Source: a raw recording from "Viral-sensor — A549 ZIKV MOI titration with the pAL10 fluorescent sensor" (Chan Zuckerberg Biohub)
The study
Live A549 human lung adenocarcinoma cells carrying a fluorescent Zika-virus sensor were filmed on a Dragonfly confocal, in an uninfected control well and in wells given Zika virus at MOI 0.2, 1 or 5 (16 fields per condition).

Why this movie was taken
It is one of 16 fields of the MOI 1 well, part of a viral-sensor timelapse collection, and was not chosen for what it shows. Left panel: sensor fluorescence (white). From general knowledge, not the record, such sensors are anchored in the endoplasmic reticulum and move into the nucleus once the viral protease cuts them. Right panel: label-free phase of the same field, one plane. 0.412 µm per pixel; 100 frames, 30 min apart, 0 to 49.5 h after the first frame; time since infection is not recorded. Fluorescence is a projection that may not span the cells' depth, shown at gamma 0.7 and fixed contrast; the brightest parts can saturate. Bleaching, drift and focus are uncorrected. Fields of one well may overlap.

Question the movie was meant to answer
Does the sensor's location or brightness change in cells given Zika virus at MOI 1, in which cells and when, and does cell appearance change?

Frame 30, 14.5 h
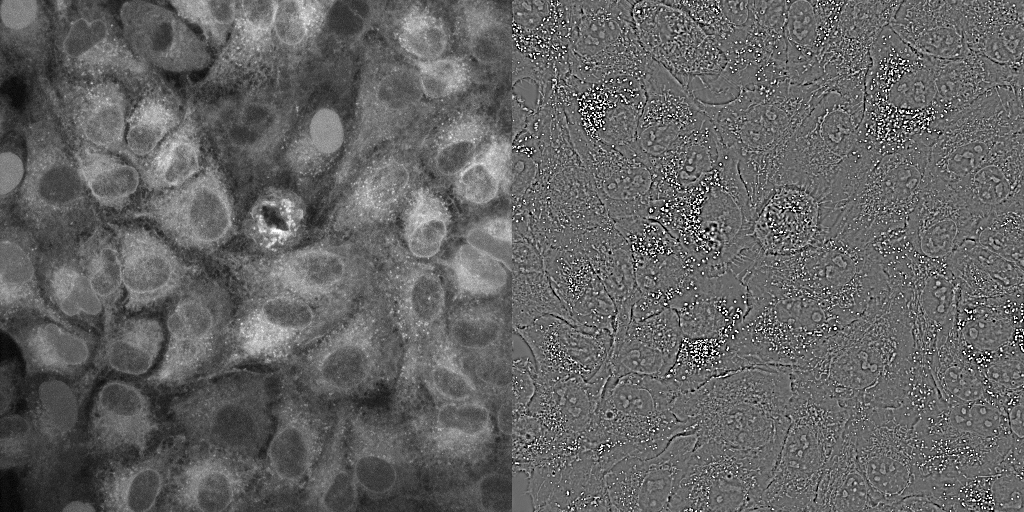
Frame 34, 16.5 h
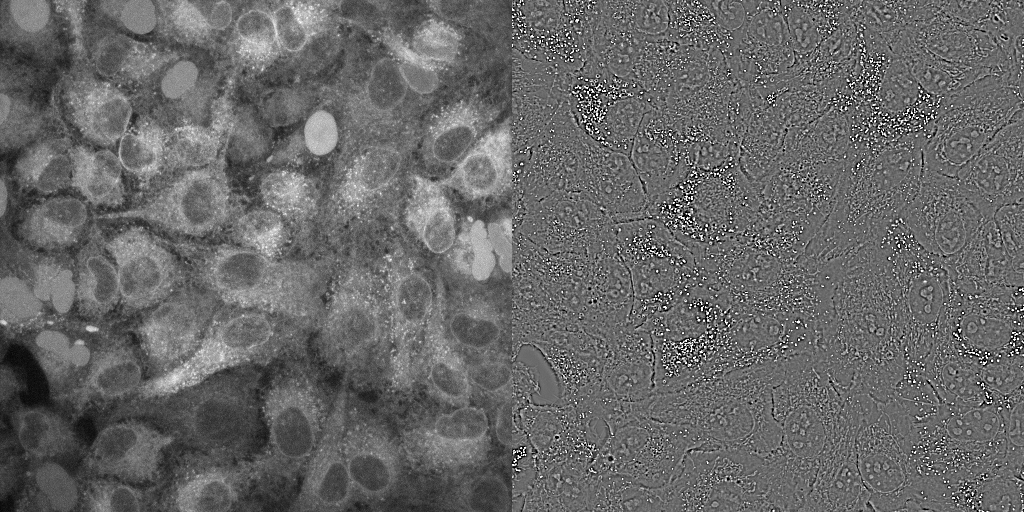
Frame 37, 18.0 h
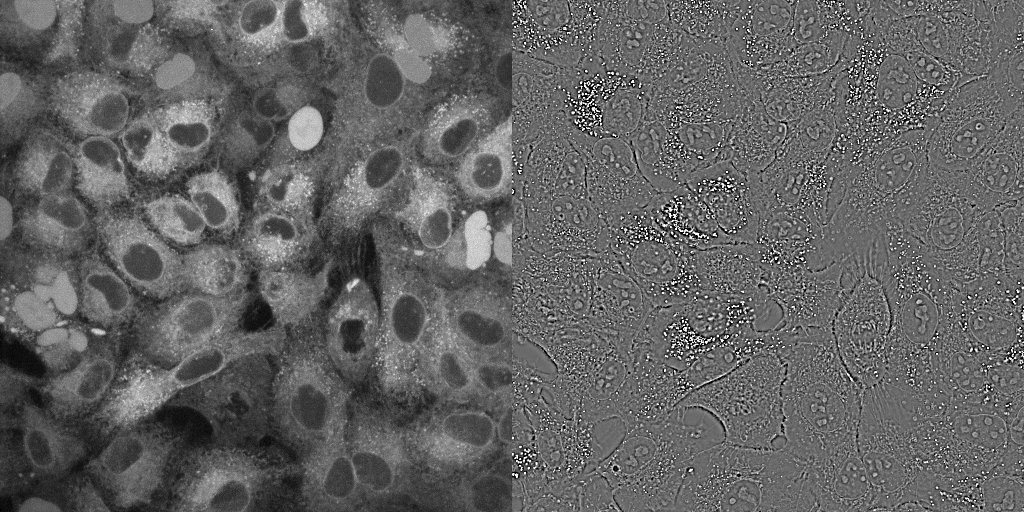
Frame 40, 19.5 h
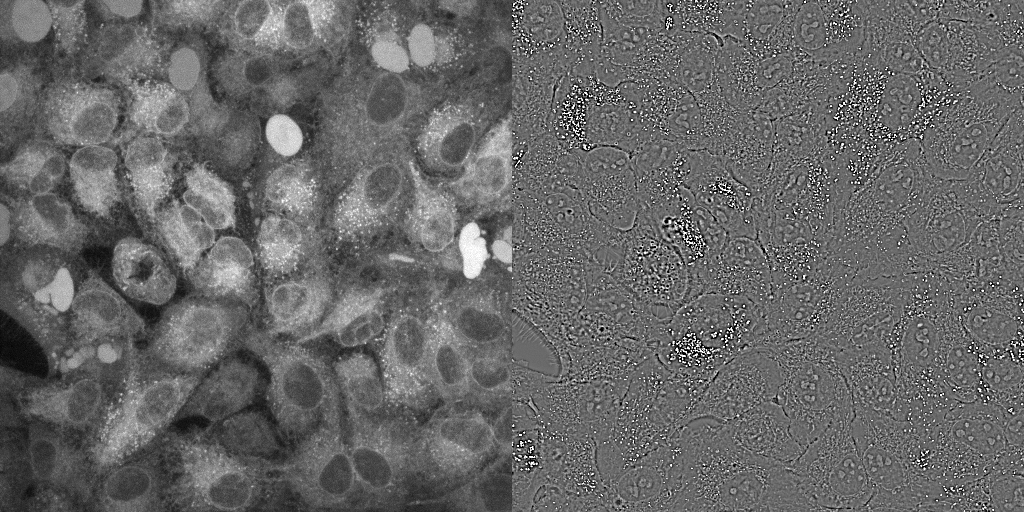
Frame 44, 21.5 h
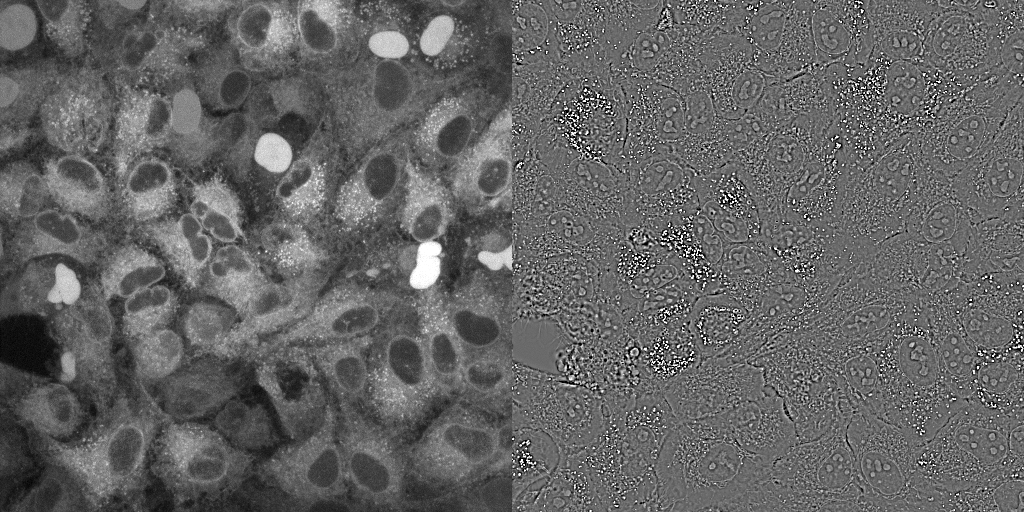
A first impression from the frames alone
Sensor fills the nuclei of three sister pairs within about 0.5-2.5 h of their birth. Seen: in the left-gap pair (born by 13.5 h), the right-edge pair (born by 13.0 h) and the left-central pair (born about 21.5 h), the mother's nucleus was not clearly filled, but both daughters filled soon after division. Known: nuclear envelope breakdown mixes nuclear and cytoplasmic contents, and mitosis reorganises the ER. Inference: division may trigger visible filling, by bringing protease-bearing membranes into contact with uncut sensor, by giving already cut fragment access to the nucleus, or by concentrating it in small new nuclei. If so, sensor onset would partly time the last mitosis and not only infection. Chance is possible because division was frequent.

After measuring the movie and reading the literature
Sensor filling of nuclei does not need division
Three pairs of newly divided cells fill their nuclei with sensor within about three and a half hours of division, but 13 of 20 traced lineages filled with no division seen beforehand and at a similar speed, so division is not required; whether it sometimes helps is untested.

No independent marker of infection or protease exists here, cells were not arrested, and all infected fields share one well. The cause of sensor filling is therefore untested; what can be tested is whether division must come first.

The first reader's three sister pairs are present. Mothers are in metaphase at frames 27 (left gap), 26 (right edge) and 43 (left centre), and both daughters fill within about 3.5 h. The left-gap daughters rise from a nucleus/cytoplasm ratio of about 0.73 to 1.0 over 2 h. Whether mothers were dark beforehand is less secure: the left-gap mother shows no trend, the right-edge mother is cut by the image edge, and the left-central mother may have been raised. Repeating the measurement moved single values by up to 0.27.

Division is not required. I traced 20 first-filling lineages in three fields. Thirteen showed no division in the traced window, usually about 10 h or more; three had divided 7-11 h earlier; four had divided within about 3.5 h. In this field one cell, followed from frame 3, fills by 13.5 h undivided, and another fills beside the left-gap pair at the same frames, undivided over a 3.5 h view. Undivided nuclei go from about 0.7 to 1.0 in 1-2.5 h, similar to daughters. In another field filling began before mitosis. In infected and uninfected cells many divisions leave dark nuclei.

Against my reading, three of six lineages in this field had just divided. With roughly 12-16% of cells that young, by an eye count, chance gives P about 0.03-0.06; over all 20 it is 0.21-0.40. Both are post hoc, and dividing cells are harder to trace, so a modest contribution of division stays possible (about 17%).

Mixing at mitosis is visible in cells already filled: signal disperses, then both daughters refill within about 0.5-1.5 h. The left-central pair could partly be this.

Projection could blur early onset in rounded daughters, and frames 37 and 44 sit at another focus, but neither makes nuclei brighten for hours.

The nearest opened paper, PMC5850402, uses a very similar reporter in A549 cells, with translocation from 9.5 h and none in mock; the passages read do not relate it to division, nor do those of PMC9640912. The remaining new part is a small, mostly negative tabulation. Preferred account, as inference: filling runs on its own clock, sisters share an infection and so fill together, and some had just divided.

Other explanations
R1. Division hastens filling in some cells (membrane mixing, access, or small new nuclei). About 17%. For: 3 of 6 in the main field, both sisters of each pair; the left-gap mother was flat. Against: 1 of 14 elsewhere; 13 of 20 undivided; similar speed. As a requirement it is rejected.
R2. Envelope breakdown only releases fragment already cut. About 6%. For: already-filled mothers disperse signal and both daughters refill within about 0.5-1.5 h (main f48-50, 002000 f43-46 and f68-70, 001001 f75-78); the left-central pair fills nearly that fast and its mother may have been raised. Against: the left-gap daughters rise over 2 h, like undivided cells.
R3. Projection or focus artefact. About 4% as a full explanation. A projection can lay cytoplasm over the nucleus of a still-rounded daughter, and frames 37 and 44 are at a different focus, so apparent onset and single ratios can shift by a frame or two. It cannot give filling that persists for hours and brightens to saturation. Display contrast is fixed; saturation affects late nuclei only.
R4. Infection alters mitotic timing (reverse cause). About 3%, untested.

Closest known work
Nearest: PMC5850402 (opened, passages). Same: ER-tethered NLS-GFP Zika protease reporter, live A549 cells, nuclear translocation from 9.5 h, near complete by 12.5 h, none in mock. Differs: the passages returned measure nuclear fraction and time to apoptosis, not delay from mitosis; they only propose using the tool to study mitosis.
PMC9640912 (opened, passages). Same: protease-released NLS reporter, dengue in U2OS, translocation from about 8 h and increasing. Differs: no mention of mitosis in the passages returned.
PMC5180086 (not opened, abstract opening only): Zika and mitosis abnormalities in neural progenitors; no sensor timing.
PMC4650138 (not opened, abstract opening only): MLV cores in mitotic and interphase cells; a division-dependent virus.
Left as new: only the small tabulation of delay since division, which is negative for a requirement.

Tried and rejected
Automatic onsets are often late, and the run stopped before saving the last two movies, so onsets were read from backward strips. Jumping backward tracks in 001001 (8, 10, 11, 14, 16, 19, 20, 27), edge cells and unclear 002000 track 21 were left out; so was 001001 13/26, whose early history leaves the frame, from the 20. Ratios before f23 in main track 8 and at f58 in 001001 track 28 are on the wrong object. Sister relations among 002000 lineages were not resolved, so 20 may exceed the independent number.
Field overlap: edge strips of the main field match other fields at most 0.60 at f61, against 0.70-0.95 for its own next frame; at f21 the test does not separate (others up to 0.76, self as low as 0.47). No overlap shown, none excluded.
Strict detector: filled nuclei sustained in infected fields; in the control six hits in five of 25 sampled frames, not persisting, not individually inspected. Its rule is contrast, so compact cells on dark ground can pass. MOI 0.2 and two controls were not opened.

